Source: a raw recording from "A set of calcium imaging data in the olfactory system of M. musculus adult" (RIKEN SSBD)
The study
The authors use in vivo two-photon GCaMP imaging at several levels of the adult mouse olfactory system to compare activity during nasal airflow (natural breathing, artificial sniffing or continuous flow) and during odors at several dilutions.

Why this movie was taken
It is one trial of many in a series on mechanosensory (airflow) responses, not chosen for its content, so it may be uneventful. It shows olfactory sensory neuron cell bodies in the epithelium (site inferred from a folder name). GCaMP (variant not recorded) brightens when calcium rises. Artificial sniffing runs at one cycle per 0.6 s (inferred), then probably an unnamed odor; its onset, about 49 s, is an estimate from this series, not a recorded time. Both panels show the same 509 x 24 µm strip, 0.66 µm per pixel. Top: gray fluorescence, fixed contrast. Bottom: dF/F against the mean of 42-47 s: black no change, red +18%, yellow +48%, white +90% or more, blue -15%, cyan -30%. 282 frames, 0.106 s apart, each the mean of 3 scans, cover 30.0-59.8 s of a 60 s recording. No motion or bleaching correction; airflow may move tissue.

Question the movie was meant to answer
Does calcium in these cell bodies change during artificial sniffing or around the probable odor time, and if so in which cells and when?

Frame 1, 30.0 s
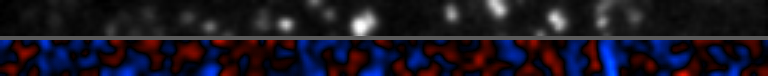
Olfactory sensory neurons are bipolar cells: each sends a dendrite to the nasal mucus, where its cilia carry usually one type of odorant receptor, and an axon to the olfactory bulb. From other work, receptor binding acts through Golf and adenylyl cyclase III to raise cAMP. This opens CNG channels, and calcium entry plus chloride efflux depolarizes the cell. Spiking then opens voltage-gated calcium channels, so GCaMP in the soma reports transduction and firing together. Isolated mouse neurons can also respond to pressure through the same cAMP cascade, so airflow alone could excite some of them. Since neighbors usually express different receptors, an odor should recruit scattered cells, while sniffing might engage a different or wider set. With a 0.6 s cycle, slow GCaMP decay would probably blur single sniffs into a sustained rise.

A dozen or more rounded somata stand out at very different resting brightness, which may reflect GCaMP expression, depth or basal calcium; brightness alone does not mark an active cell. No soma is clearly above its 42-47 s level: the small rises and falls are mottled across cells and dim tissue alike, as expected from noise. One stronger decrease beside a right-hand cell group could be lower calcium or slight tissue displacement.

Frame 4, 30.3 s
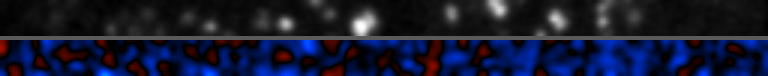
No neuron shows a calcium response over this 0.3 s, about half of one artificial sniff cycle. The somata keep their places and relative brightness, while the whole strip shifts from a mottled mix slightly above its 42-47 s level to one mostly a few percent below it. Dim tissue between the cells takes part as much as the somata do, which argues against calcium falling in particular neurons. The swing is also fast: GCaMP signals in cell bodies usually take several hundred milliseconds or more to decay. A slight focus shift as airflow or breathing moves the mucosa, or a shared fluctuation in detected light, is more likely, and half a cycle cannot show whether it follows the sniffs.

The decrease beside the right-hand cell group recurs in the same place before merging into the general dip, so it is probably not random noise. Its narrow shape along the cells' edge fits a small difference in tissue position from the 42-47 s reference, though lower calcium remains possible.

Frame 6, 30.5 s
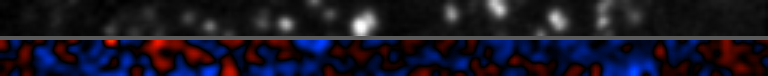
No neuron starts a calcium response here: the general dip lifts within about 0.2 s, and the strip returns to a patchwork of small rises and falls around its 42-47 s level. Somata and the dim tissue between them recover together, so this was probably not many neurons clearing calcium and then refilling. Slight mucosal movement or a shared fluctuation in detected light still fits better. The dip and recovery roughly fit within one 0.6 s sniff cycle, but a single swing cannot tie them to airflow.

The largest rises lie among the faint cells on the left, but they change shape from frame to frame and spill beyond the cell outlines. Where resting fluorescence is low, small fluctuations make large fractional changes, so these are not evidence of activated neurons. The right edge of the right-hand group eases but stays below its reference level, by roughly 7-12%, so a small, lasting difference in tissue position remains a reasonable reading there.

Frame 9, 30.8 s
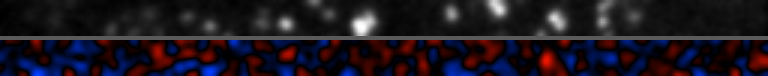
No neuron shows a clear calcium response in this interval, which spans about half a sniff cycle. The somata keep their resting brightness, and most small rises and falls rearrange within 0.1 s, far faster than GCaMP in a cell body would normally decay.

One rise lasts longer. It sits at the left flank of a bright soma pair in the right half of the strip, recurs over three frames and is strongest now. A calcium rise in that neuron should brighten the soma as a whole, yet the cell's center barely changes. For part of the interval, the left flank of another bright cell also rises, while the right flank of the right-hand cell column stays low. This pairing suggests the tissue lies slightly to the left of its 42-47 s position for part of the interval, by less than 0.1 µm, perhaps through mucosal movement. A weak signal in a neighboring dim cell or process remains possible.

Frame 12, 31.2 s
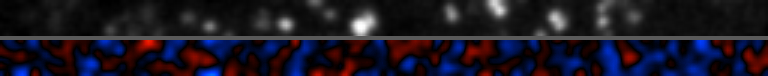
No neuron begins a calcium response here. Most of the strip, especially its middle and right half, sinks a few percent below its 42-47 s level, deepest at about 31.1 s, then largely returns to a mottled patchwork by 31.2 s. Somata and the dim tissue between them fall together, while the somata hold their places and relative brightness. This repeats the earlier shared dip and again fits mucosal movement or a fluctuation in detected light better than many neurons clearing calcium at once. The lowest points of the two dips are about 0.7 s apart, which the 0.1 s sampling leaves compatible with the 0.6 s sniff cycle, though two events alone cannot settle their rhythm.

The rise beside the bright soma pair spreads outward, then fades within about 0.3 s, which argues against a sustained signal in a neighboring cell. Now the dim cell beside the right-hand column rises slightly while the column's right flank falls. That could again be a small leftward shift, but the rise appears in only one frame.

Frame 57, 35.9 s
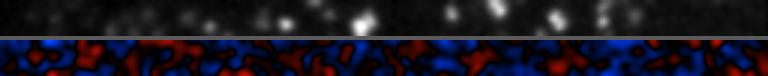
No strong, cell-wide calcium response has developed by 35.9 s. Between 31.2 and 35.9 s the somata keep their positions and relative brightness, so several more sniff cycles have not visibly recruited neurons or built up calcium across the population. What does repeat is a shared brightness ripple of about 3-4% to either side of the mean, with a period close to 0.6 s, including the dips near 35.3 and 35.8 s. Most somata and the gaps between them move in phase, and the tissue shifts sideways by a few hundredths of a micrometer in the same rhythm. Sniff-linked movement of the mucosa, mostly a small change of focus, is therefore the likely cause; a real calcium ripple common to all cells is less likely.

The lower soma of the bright pair left of the right-hand column deserves watching. From about 32.4 s it sits roughly 5-10% above its 42-47 s level, most clearly from 34.8 s, with the shared dips superimposed. The rise overlies the cell but extends past its left edge, while the column's right side stays low. A slow local drift probably explains it, but slightly higher calcium in that neuron remains possible.

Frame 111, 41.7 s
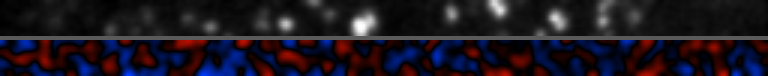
One neuron shows a weak, slow rise while the rest stay at baseline. The dim cell right of the column climbs from about 37.5 s and averages roughly 5-8% above its 42-47 s level through the end of this interval, strongest near 40 s. The rise is centered on the soma rather than on a flank, and the cell's position barely changes, so sideways movement is a poor explanation. A small calcium increase, spontaneous or airflow-driven, is possible; so is a slow local change of focus. The pulses riding on it, about 0.6 s apart, are the same ripple its neighbors show and are not evidence of separate sniff responses in this cell.

That shared ripple continues at a 0.60 s period, with dips near 40.6-40.7 and 41.2 s and a rise near 40.9 s between them. Recovery after 41.2 s takes about 0.1 s, faster than somatic GCaMP normally changes, and somata and gaps move in phase, so sniff-linked mucosal movement fits better than calcium cycling. Calcium has not risen across the population. The slow rise in the lower soma of the bright pair does not persist: it fades to its reference level by about 40 s.

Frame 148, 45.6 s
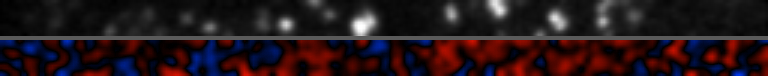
The sensory neurons are at rest as the estimated odor time approaches. The dim cell right of the column, still slightly raised at the start of this interval, is back at its reference level by about 43 s, so its weak rise lasted some 5 s. No other soma shows a cell-wide rise. Most of these frames fall inside the 42-47 s reference, so a steady calcium level here would be averaged out. The better evidence is that most earlier frames were within a few percent of this reference; the exceptions are a few cells, mainly the column's edges and one left soma, that sat about 5% lower. This argues against a general build-up during sniffing.

The shared swing continues at a 0.60 s period, low near 44.7 s, slightly high at 45.2 s, low again at 45.4 s and high by 45.6 s. The last reversal takes about 0.1 s and includes gaps between somata, too fast and widespread for ordinary somatic GCaMP kinetics. Its rhythm matches the sniffs, so sniff-linked mucosal movement is the likely cause. The persistent one-sided flank changes are not evident now, as expected if they reflected displacement from this reference position.

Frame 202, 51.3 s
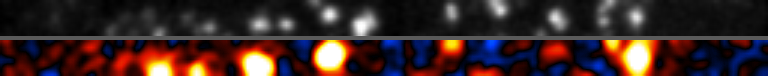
A scattered subset of olfactory sensory neurons switches on in this interval, probably in response to odor. The strong mid-strip soma leads, rising from about 48.4 s. The two large left responders follow near 48.8 s, the dim cell right of the column and the middle-right cell near 48.9-49.0 s, and the column's upper part more slowly after about 49.2 s. By 51.3 s four somata have at least nearly doubled their fluorescence, the small soma between the two left responders is strongly raised, and weaker rises hold in the middle-right cell, the column's upper part and the upper member of the bright pair. The brightest soma and several others stay near baseline without shifting position, so tissue movement cannot explain this pattern.

The onsets fit the estimated 49 s. In two other trials of the series the four strongest cells turn on within about 0.2 s of the same times, in much the same order, which points to a controlled stimulus. Different receptors, with different affinities, best explain who responds and how soon; an airflow change at odor switching remains possible. The mid-strip soma and the column's upper part are still climbing, while the middle-right cell has already leveled off. The 0.6 s ripple in responders is no larger in proportion than in silent neighbors, so it shows no separate sniff-by-sniff calcium steps.

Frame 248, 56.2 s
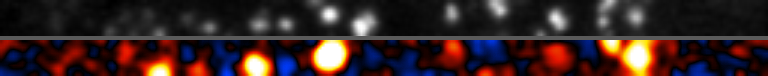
The neurons now follow different time courses rather than fading together, about 7 s after the estimated odor onset. The two large left responders have lost about a third of their rise since 51.3 s, the small one between them about half, and the middle-right cell has dropped to a modest rise. The cell right of the column has declined only slightly. In contrast, the mid-strip soma kept climbing until about 54 s and is still brighter than at 51.3 s, which the saturated dF/F scale hides but raw fluorescence shows; the column's upper part also kept rising, to about 55 s. Calcium-calmodulin inhibition of CNG channels (PMC7198493) and calcium extrusion could produce the declines, as could falling odor. The odor's end time is unknown, so adaptation and recovery cannot be separated. Cells still climbing while others fall suggest that odor withdrawal alone does not set the time course.

The bright pair left of the column keeps a modest rise, strongest in its upper soma, which favors weak activation over displacement. The soma just right of the second large left responder sits about 5% below baseline. Odor-suppressed sensory neurons have been reported in vivo, less readily in somata than in glomeruli (PMC7335155), but this cell sat equally low near 30-33 s, so slight tissue drift is at least as likely.

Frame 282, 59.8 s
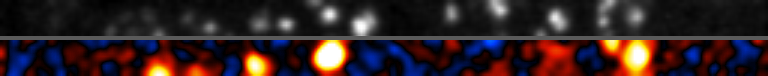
The responding sensory neurons are still recovering slowly as the movie ends, about 11 s after the estimated odor onset. The strong mid-strip soma and the cell right of the column stay at the top of the dF/F scale. Raw fluorescence shows that saturation hides a gradual decline: the mid-strip soma has lost about 15% of its peak rise and the cell right of the column about a quarter. The second large left responder has lost about 60%, the column's upper part about a fifth, and the middle-right cell well over half. The upper soma of the bright pair holds its small rise of roughly a quarter, without decline. Lingering odor, or slow calcium extrusion after strong entry, could explain the long tail; these frames cannot separate them.

The soma beside the second left responder returns to baseline by the last second, weakening the case for odor suppression.

A 0.6 s ripple of about 4-7% remains in most responders and silent neighbors alike, in nearly the same phase and of similar proportional size as before the odor, so it most likely reflects sniff-linked tissue movement rather than calcium pulses. Across the trial, sniffing before the odor recruited no neuron strongly, whereas a scattered subset responded around the probable odor time, favoring odor over airflow as the trigger here.

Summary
Olfactory sensory neurons turn odorant binding, and in some cells perhaps airflow pressure, into cAMP, CNG channel opening and spiking; GCaMP in the soma reports the resulting calcium. From 30 to about 48.3 s no soma responded strongly. Most somata and the gaps between them shared a ripple of a few percent at a 0.60 s period, the sniff rhythm. It runs in nearly the same phase across the strip, accompanies tissue shifts of about 0.04 µm and persists after the odor, so it is probably mucosal movement. The dim cell right of the column also showed one weak, slow rise, about 5-8% from roughly 37.5 to 43 s, centered on its soma.

From 48.4 s calcium rose in a scattered subset: first the mid-strip soma, then the two large left responders near 48.8 s and the cell right of the column near 48.9 s. By 51.3 s these four had nearly doubled their fluorescence or more and several others had risen less, while the brightest soma did not respond. Differences in receptor type probably explain this recruitment. The mid-strip soma kept climbing to about 54 s while other cells were already falling, and recovery was incomplete at 59.8 s.

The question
Partly. Calcium clearly rose around the probable odor time, between 48.4 and about 49.5 s, in a scattered subset: strongly in two large left somata, the mid-strip soma and the cell right of the column, clearly in the small soma between the left two, and more weakly in the column's upper part, the middle-right cell and the upper soma of the bright pair. The four strongest cells responded at nearly the same times in two other trials of the series, so the response is tied to the stimulus schedule. Odor is the likely trigger, but its timing was estimated from this series, and an airflow change is not excluded. Artificial sniffing recruited no cell strongly. The shared 0.6 s ripple is better explained by movement, the weak 37.5-43 s rise in one cell remains ambiguous, and without a no-flow period a steady airflow response would be missed.

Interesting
1. The cell right of the column brightened weakly for about 5 s during sniffing before responding strongly later. Its 0.6 s pulses are shared with neighbors, but the slow rise is its own and sits on the soma. It did not recur at that time in two other trials, so spontaneous activity or a local focus change is as likely as airflow sensing. Confidence is low. Motion-corrected trials with sniffing stopped or its rate changed, then cAMP-pathway block, would test this.

2. Time courses differed between neurons: the middle-right cell leveled off near 50 s and lost over half its rise, while the mid-strip soma started first, climbed for over 5 s and lost only about 15% by the end. Receptor affinity, adaptation or calcium extrusion may differ. I am fairly confident of the difference because raw fluorescence shows it despite dF/F saturation. Odor dilutions and pulse lengths, with recorded odor offset, would help separate the causes.

3. Resting brightness did not predict responsiveness: initially dim cells responded strongly, many other dim cells did not, and the brightest stayed silent. Low resting calcium might leave more room for a rise, but GCaMP expression or receptor choice may explain it. The observation is firm, its cause unknown. A calcium-independent reference fluorophore and an odor panel would separate these.

